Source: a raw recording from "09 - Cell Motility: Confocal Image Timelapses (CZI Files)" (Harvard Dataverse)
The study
No paper text is supplied. Live cells with a constitutive red reporter were imaged hourly in hydrogels (3D culture inferred) in four sessions. Conditions are Control, Stiff and CondMed (inferred: untreated, stiffened gel, conditioned medium), with three gels each and three fields per gel. Species, cell type and gel composition are not stated.

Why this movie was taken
It is one routine recording in a cell-tracking collection, not chosen for any event: Control, gel 3, field 3, last session. Both panels show the same 639 µm field (10x/0.30; 1.07 µm/pixel). Left, grey: red reporter, maximum projection of 27 planes (nominal step 5.67 µm). Right: the same signal in red over brightfield, middle plane only, used to track gel drift. Ten frames, 1 h apart, labelled hours 65-74 (file clocks suggest up to 1 h earlier); what hour 0 marks is unknown. Projection hides depth. Drift is uncorrected, so motion shared by the whole field is gel or stage drift. Cells can brighten or fade by moving into or out of the imaged depth; lack of red does not mean lack of reporter. Contrast is fixed within this movie; the brightest parts saturate. Large round outlines are unidentified.

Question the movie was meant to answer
How, if at all, do individual cells move or change shape in a control hydrogel over these hours, once shared drift is discounted?

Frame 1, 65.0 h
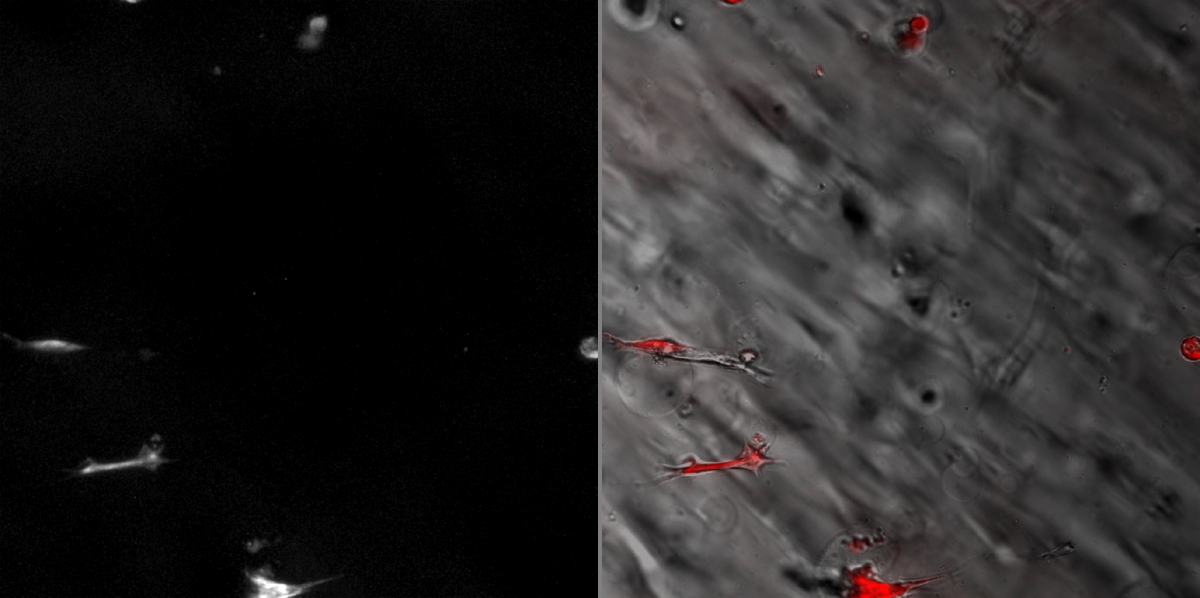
A few cells, sparsely embedded in a hydrogel, are already shaped for pulling on and exploring their surroundings. In other 3D cultures, elongated cells like these push out actin-rich protrusions, grip the matrix through adhesions such as integrins, and use actomyosin contraction to haul the body and nucleus forward. The mesh resists this, and the nucleus is the largest obstacle (PMC6158345), so a cell usually has to squeeze through, deform or degrade the gel to advance, and it can extend and retract its processes for hours without travelling. The constitutive reporter shows where the cell body is, not signalling or force. The hourly series asks whether the cells move or merely reshape in the control gel.

At 65 h, one cell is a spindle about 145 µm from tip to tip in brightfield, drawn out into fine processes at one end and splayed into several short points and one thin axial spike at the other, so its front cannot yet be assigned. Above it, a second spindle adjoins a long strand visible in brightfield but with little reporter, which may be a thin process, a dim neighbour or material left behind. A brighter, spread cell at the lower edge extends a tapering process, whereas the cells near the top and at the right edge are compact and rounded, perhaps unspread, retracted or unhealthy. One frame cannot show movement.

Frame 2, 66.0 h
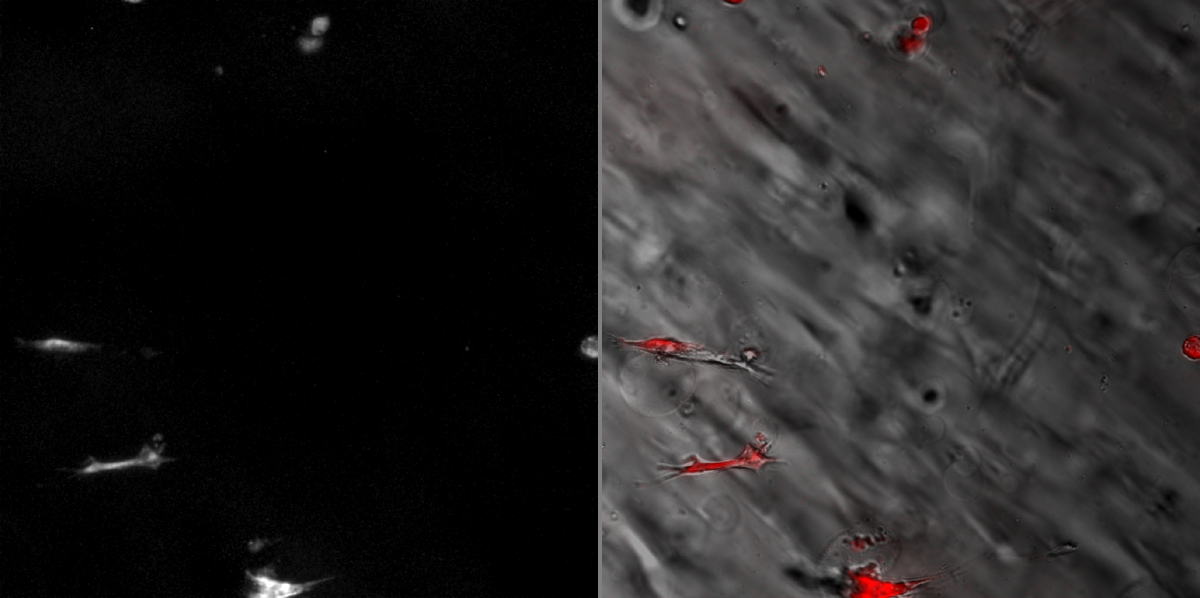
The upper spindle is shifting its contents toward the neighbouring strand, emptying the process at its far end while its strand-side tip lengthens. The whole field drifted only about 2 µm, yet both ends of the cell's reporter signal moved roughly 10 µm toward the strand. The thick middle barely moved, so this is an early polarised rearrangement rather than clear travel. A faint brightfield outline still runs along most of the far process, so the cell has probably thinned and drained it rather than fully retracted it, perhaps by contraction driving cytoplasm toward the strand, though tilting out of the imaged depth could contribute. Reporter reaching along the strand makes it more likely to be a thin extension of this cell or a path it follows, without deciding which.

The lower spindle stays anchored: its long fine processes and splayed end keep their places, with only slight remodelling at the short points. The bottom cell's tapering process looks shorter in reporter, perhaps a partial retraction. The rounded cells show no spreading, although the dimmer of the top pair brightens and shifts by several micrometres, probably moving within the imaged depth.

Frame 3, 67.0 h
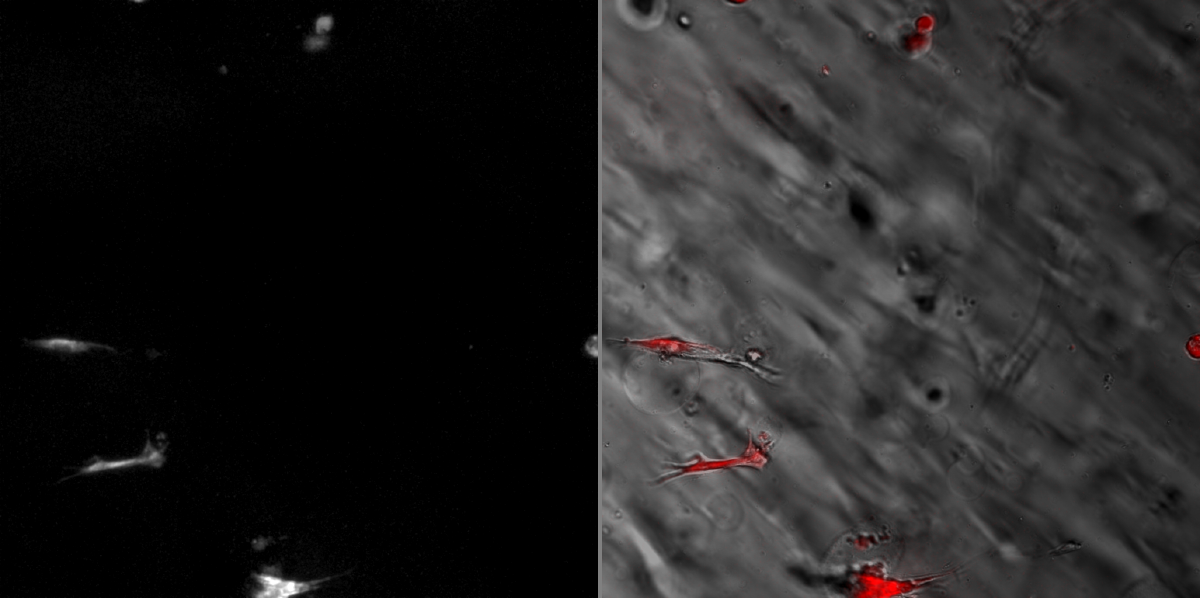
The lower spindle is swapping protrusions at both ends rather than travelling. At its splayed end, the point directed along the cell axis has withdrawn by roughly 25 µm, while a side point has grown into a thin spike, a net gain of about 15 µm. At the opposite end, one fine process now carries reporter about 15 µm farther and is thicker in brightfield, so the cell is filling or lengthening it at the same time. Its body holds still once the shared drift of about 4 µm is discounted. Probably adhesions under the lost point failed or disassembled while actin assembly drove the new spike, so the cell is testing its matrix in other directions.

The upper spindle extends reporter about 15 µm farther along the strand, strengthening the case for a continuous process or a path it follows. Its body stays put. Its far process is now a thin straight thread with a bead near its base, and reporter has drawn back about 5 µm toward the bead, so that end is still thinning, perhaps under tension, and translocation remains unproven.

The bottom cell's tapering process is visibly longer again, by about 20 µm, so its earlier shortening was temporary or a focus change. The rounded cells still do not spread.

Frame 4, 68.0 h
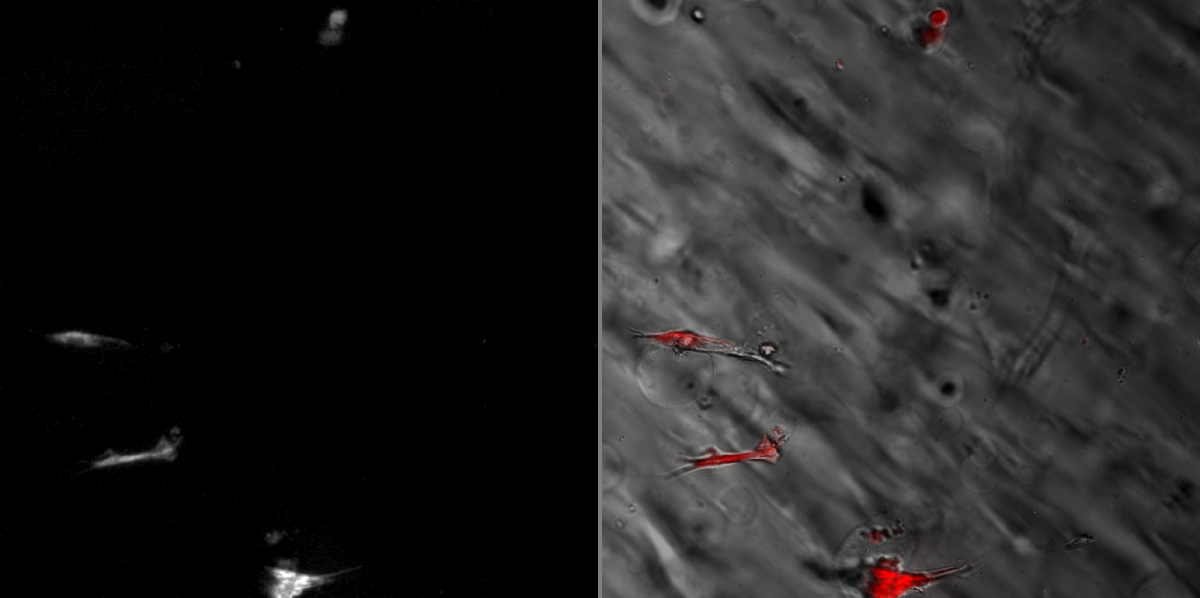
The lower spindle is giving up the protrusion it had just made. Its side spike has shortened by roughly 14 µm into a broad, triangular point, giving back nearly all of the previous hour's gain, while its body stays anchored. Reporter in its long fine process also recedes by about 6 µm, although the outline there shortens little. Probably the spike's adhesions never matured enough to bear load, so actomyosin tension or actin disassembly drew it back. This supports probing without commitment to a new direction.

The upper spindle goes on draining its far process. The thread and bead have been replaced by two prongs whose outline is about 10 µm shorter, and these still reach nearly 20 µm beyond the main reporter signal. The cell has therefore pulled back only part of the process and emptied the rest; a mild dimming shared by all cells exaggerates the loss in reporter. Its thick middle and strand-side reporter tip hold position, so it is compacting rather than travelling, though repeated loss at that end keeps polarisation toward the strand plausible.

The whole field drifted about 16 µm, accounting for nearly all the apparent displacement and carrying the rounded edge cell out of view. The rounded cells near the top still do not spread.

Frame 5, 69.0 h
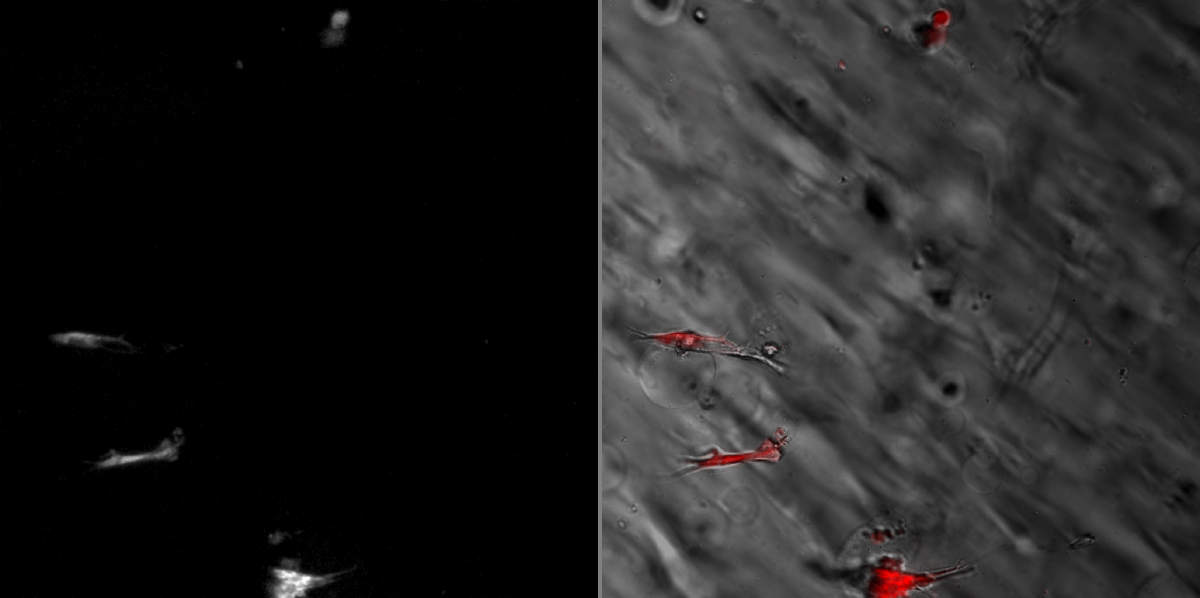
The upper spindle is now branching at the end beside the strand. A new spike about 10 µm long angles away from the strand, and a second, fainter branch of reporter now runs along the strand's near edge and joins the tip of the first. The spike appears in both reporter and brightfield, so it is probably a real actin-driven protrusion rather than a tilt into focus. The strand branch emerges while every cell is slightly dimmer, so general brightening cannot explain it; the near part of the strand therefore probably belongs to this cell, whereas the far part stays dim and could still be a neighbour. The strand's far end, forked earlier, now shows a single tip, either a withdrawn prong or one lost from focus. The thick body stays put once shared drift of about 3 µm is discounted, so the cell is exploring from that end without hauling itself forward. At the opposite end, reporter has almost vanished from the prongs but their outline persists, so the process is drained rather than gone.

The lower spindle neither regrows its lost spike nor withdraws the broad point left behind. A small side bulge near its fine processes enlarges by perhaps 5 µm, while its body remains anchored. The rounded cells still do not spread.

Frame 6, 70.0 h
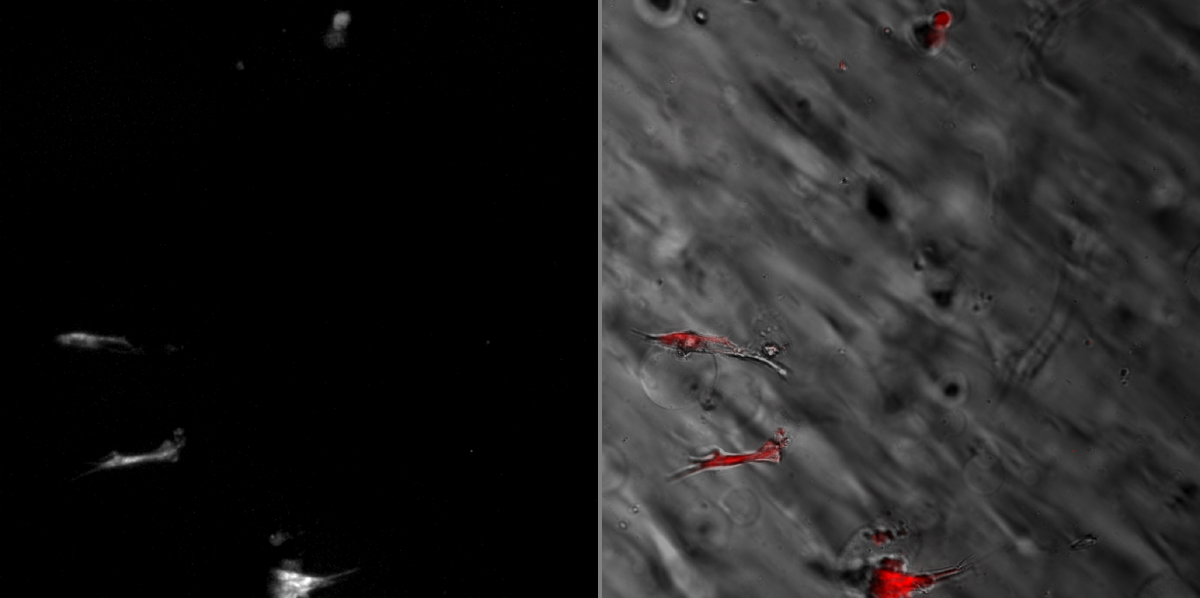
The lower spindle has shifted its activity to the end with the fine processes. Reporter now runs about 15 µm farther into one of them, which is also thicker and sharper in brightfield. A faint outline already reached roughly as far an hour ago, so cytoplasm is probably filling and widening an existing process more than actin is building a new one. The gain also appears in the projection, so refocusing alone is unlikely to explain it, though tilting of the process may contribute. The side bulge beside it flattens slightly, while the body and splayed end stay put. With both ends remodelling, the cell still has no settled front.

The upper spindle has withdrawn nearly all of its new spike, another probe that did not last an hour. Reporter at the opposite end recedes by perhaps 5 µm, but the outline there persists, so this may be redistribution of cytoplasm. Neither body travels beyond the shared drift of about 2 µm, and the rounded cells near the top still do not spread.

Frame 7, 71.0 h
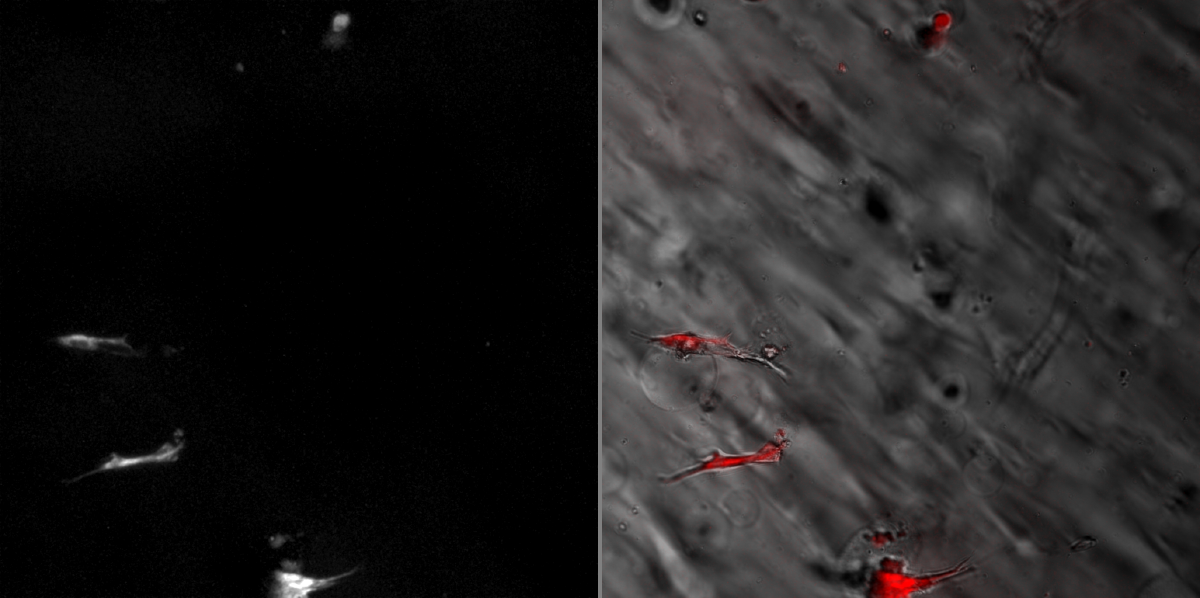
The lower spindle is consolidating its fine-process end into one longer arm. The process that filled last hour now reaches roughly 10 µm farther in both reporter and brightfield. Reporter brightens in every cell this hour, so the outline is the safer evidence; because it advances too, filling alone no longer explains the gain. Actin assembly is probably extending the tip, though the process may also be tilting into view. The shorter prong beside it has largely disappeared, leaving a smooth shoulder, so the cell has probably withdrawn it or merged it into the main arm. This is the first extension here sustained over two hours, but the body and splayed end hold position, so neither traction nor a committed front is shown.

The upper spindle again puts out a thin spike about 10 µm long, near where its previous one withdrew, suggesting repeated probing from a locally active site. Its branch along the strand gains reporter even relative to the body, so the cell is loading that end. Its body stays put beyond the shared drift of about 1–2 µm, and the rounded cells near the top still do not spread.

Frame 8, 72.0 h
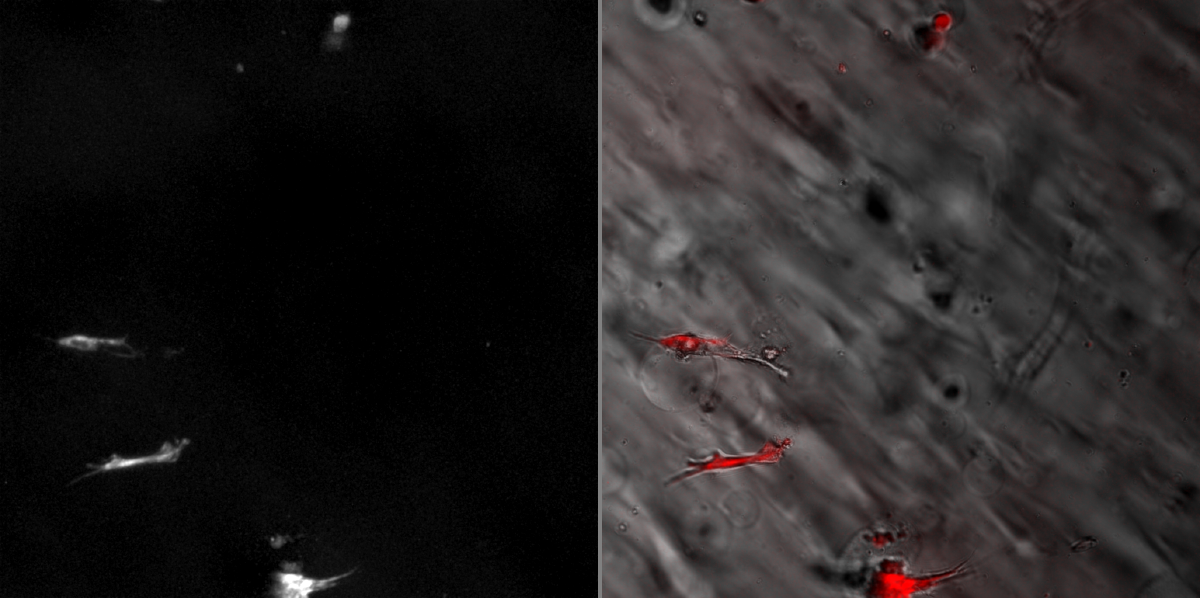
The lower spindle is probing from both ends again, without choosing one. At the fine-process end, a prong about 15 µm long stands beside the main arm, where the previous hour showed only a smooth shoulder. That prong either regrew or separated from the arm, perhaps by tilting back into view. The arm itself stops advancing and may have lost about 5 µm, so the previous extension did not begin sustained advance. At the splayed end, the rounded knob that had sat beside the cell has left its former place, and a short arm already present next to it now ends in a similar knob about 10 µm away. The knob may have been drawn onto that arm, or the cell may have absorbed it while the arm's own tip swelled; hourly frames cannot tell. The central body stays put with almost no shared drift, so it remains anchored.

The upper spindle keeps its short spike, unlike the previous one, suggesting firmer adhesion. Its strand-side branches carry more reporter relative to the body, and a faint trace of reporter is re-entering the long-drained process at the opposite end, but its body does not travel. The rounded cells near the top still do not spread.

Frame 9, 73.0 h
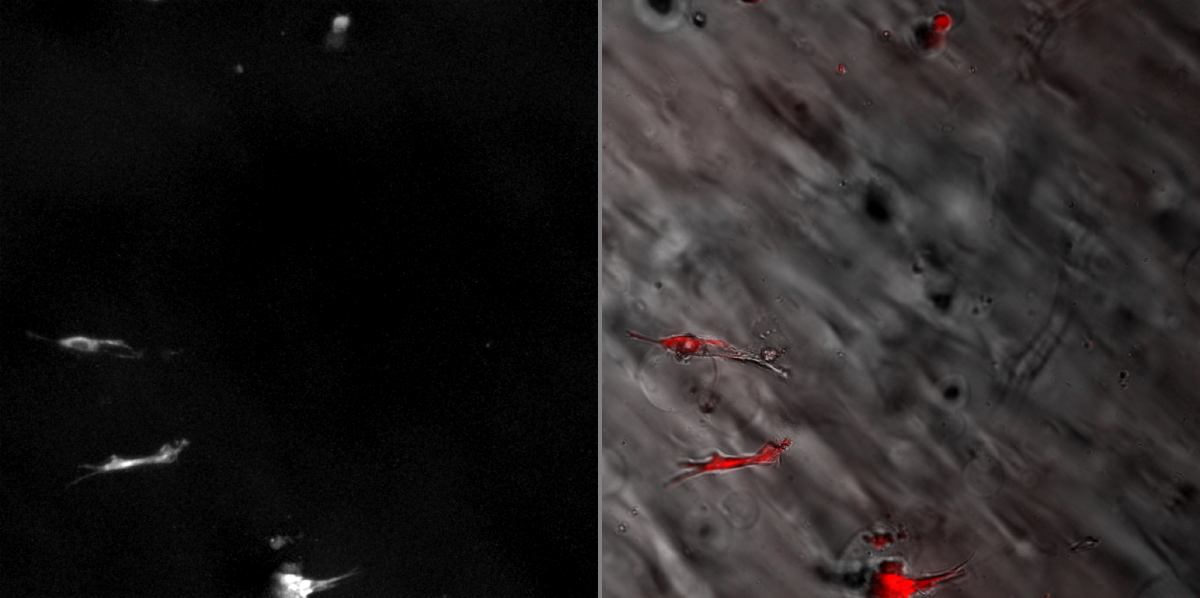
The upper spindle has reversed the earlier draining of the end away from the strand. Reporter, only a faint trace along the inner part of the process an hour ago, now runs its full length of about 30 µm, while the body stays essentially in place with almost no shared drift. The process gains roughly threefold on the small brightening of the body, so brighter imaging alone does not explain it. A fine outline already reached most of that distance an hour ago, so the cell is probably refilling and thickening a retained process, with perhaps a few micrometres of new growth at its tip. Contractile pressure or relaxed tension could drive cytoplasm into it. This weakens my reading of that end as a committed rear and of the cell as polarised toward the strand.

At the opposite end, the short spike has withdrawn or folded into the strand-side branch, so its survival last hour did not show firm adhesion. The cell is occupying processes at both ends without travelling.

The lower spindle keeps its knobbed tip, and its second prong lengthens by about 7 µm beside a steady main arm, but its body remains anchored. The rounded cells still do not spread.

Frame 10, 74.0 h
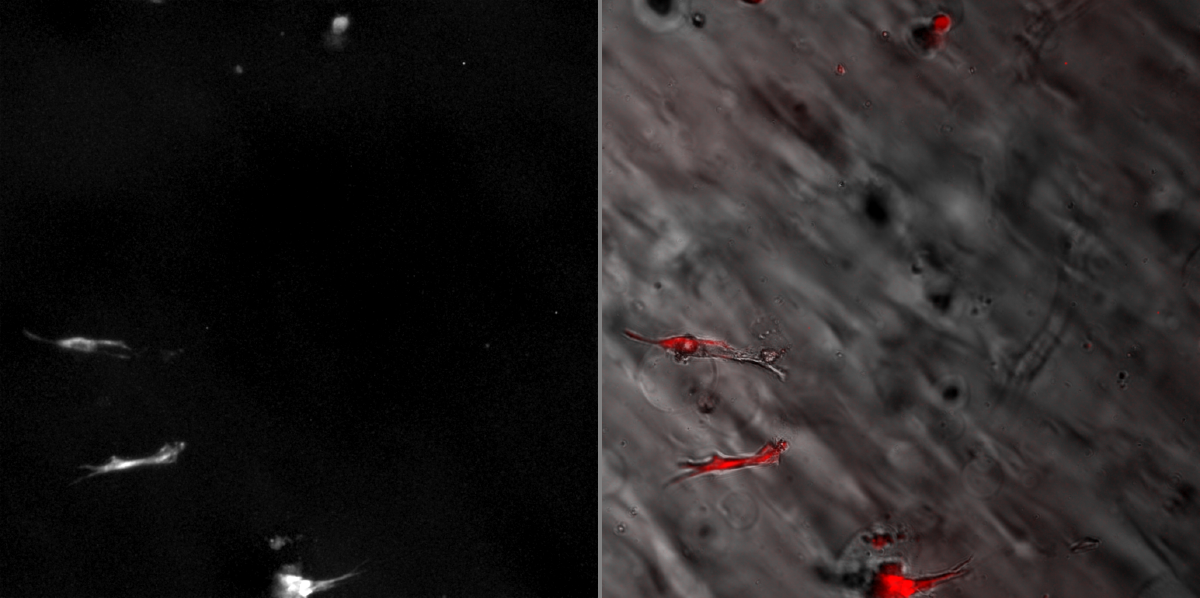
The upper spindle is shifting its occupied length away from the strand by redistributing its contents rather than travelling. The process that refilled last hour is now thicker and more evenly filled, and its tip reaches perhaps 3 µm farther, while reporter beside the strand recedes by roughly 10–15 µm in the projection. The thick body stays put with almost no shared drift. Contraction on the strand side may be pushing cytoplasm toward the other end, though tilting could contribute. Maintaining that process for a second hour further weakens my early reading of it as the rear. The dim strand persists, its identity unresolved.

The lower spindle pulls in its knobbed tip by about 5 µm into a more compact end, and its two prongs persist beside an anchored body. The bottom cell's tapering process lengthens by perhaps 5–10 µm. The rounded cells near the top still do not spread.

Over these nine hours, the two spindles repeatedly remodelled their processes without clear body translocation. That fits anchored probing, but the movie cannot show whether adhesion, matrix confinement or weak polarity limits travel.

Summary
Elongated cells in a hydrogel can reshape for hours without travelling: they extend and withdraw processes, but the body advances only if new adhesions bear load and the surrounding mesh yields. That mechanism comes from other 3D systems; actin, adhesion and force were not imaged here. The lower spindle replaced one protrusion with a side spike at 67 h while filling a fine process at the other end, lost the spike by 68 h, lengthened its fine-process arm at 70–71 h, then remodelled both ends at 72 h. The upper spindle drained reporter from its far process between 65 and 70 h while loading branches beside and along the dim strand, probed briefly there at 69 and 71–72 h, then refilled the far process at 73–74 h. The bottom cell shortened and lengthened its tapering process. The compact cells near the top never spread. Neither spindle established a lasting front, so the pattern fits anchored probing, probably with weak polarity, confinement or both.

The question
The movie answers partly. The two spindles clearly change shape. Comparing 65 with 74 h, drift of roughly 25 µm, nearly all before 70 h, accounts for their displacement; once it is removed, brightfield features of both cell bodies stay within about 2–3 µm of their starting places, close to the limit of the drift correction. Within the still outlines the contents shift: the centre of the reporter moves about 14 µm toward the strand in the upper spindle by 72 h, then partly back, and about 8 µm toward the fine processes in the lower one. Shape change shows best at 67 h (side spike), 70 and 72 h (lower spindle's ends), and 70 versus 74 h (upper spindle's far process drained, then refilled). Reporter in nearly all the cells dims toward 70 h and brightens after it, as it also largely does in two other control gels imaged over the same hours, so this shared change is probably an imaging effect; faint tips near 69–70 h may be under-read. The bottom cell is cut by the field edge, so its travel is uncertain. Movement in depth, excursions between hourly frames, and slower migration remain untested, and one field cannot represent the control condition.

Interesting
1. The upper spindle's far process refills along nearly its original course: after drift correction, the reporter tip at 74 h lies close to its visible 65 h position. A brightfield outline persists there through the drained hours, which favours a retained process over regrowth along an empty matrix track, although the field edge may have cut off the first tip. Its emptying and refilling exceed the shared brightness change; the cause is unknown. Membrane and matrix labels, imaged every few minutes, would separate process from track.

2. The spindle aligns with a strand containing little reporter. From 69 h a reporter branch runs along its near part and strengthens relative to the body, so that part probably belongs to this cell; the far part could be its thin extension, a dim neighbour or a guiding track. A membrane dye with nuclear stain and full z-stacks would tell, and cutting the strand by laser would test mechanical coupling.

3. The lower of the paired rounded bodies near the top has about two-thirds of its neighbour's signal at 66 h but only about a quarter to a third by 72–74 h, while the neighbour recovers with the rest of the field. It may be dying and leaking reporter, or leaving the imaged depth, which its blurred image would also fit. Confidence in the relative fading is fair, in the cause low. Viability and caspase dyes with depth-resolved intensity would test this.

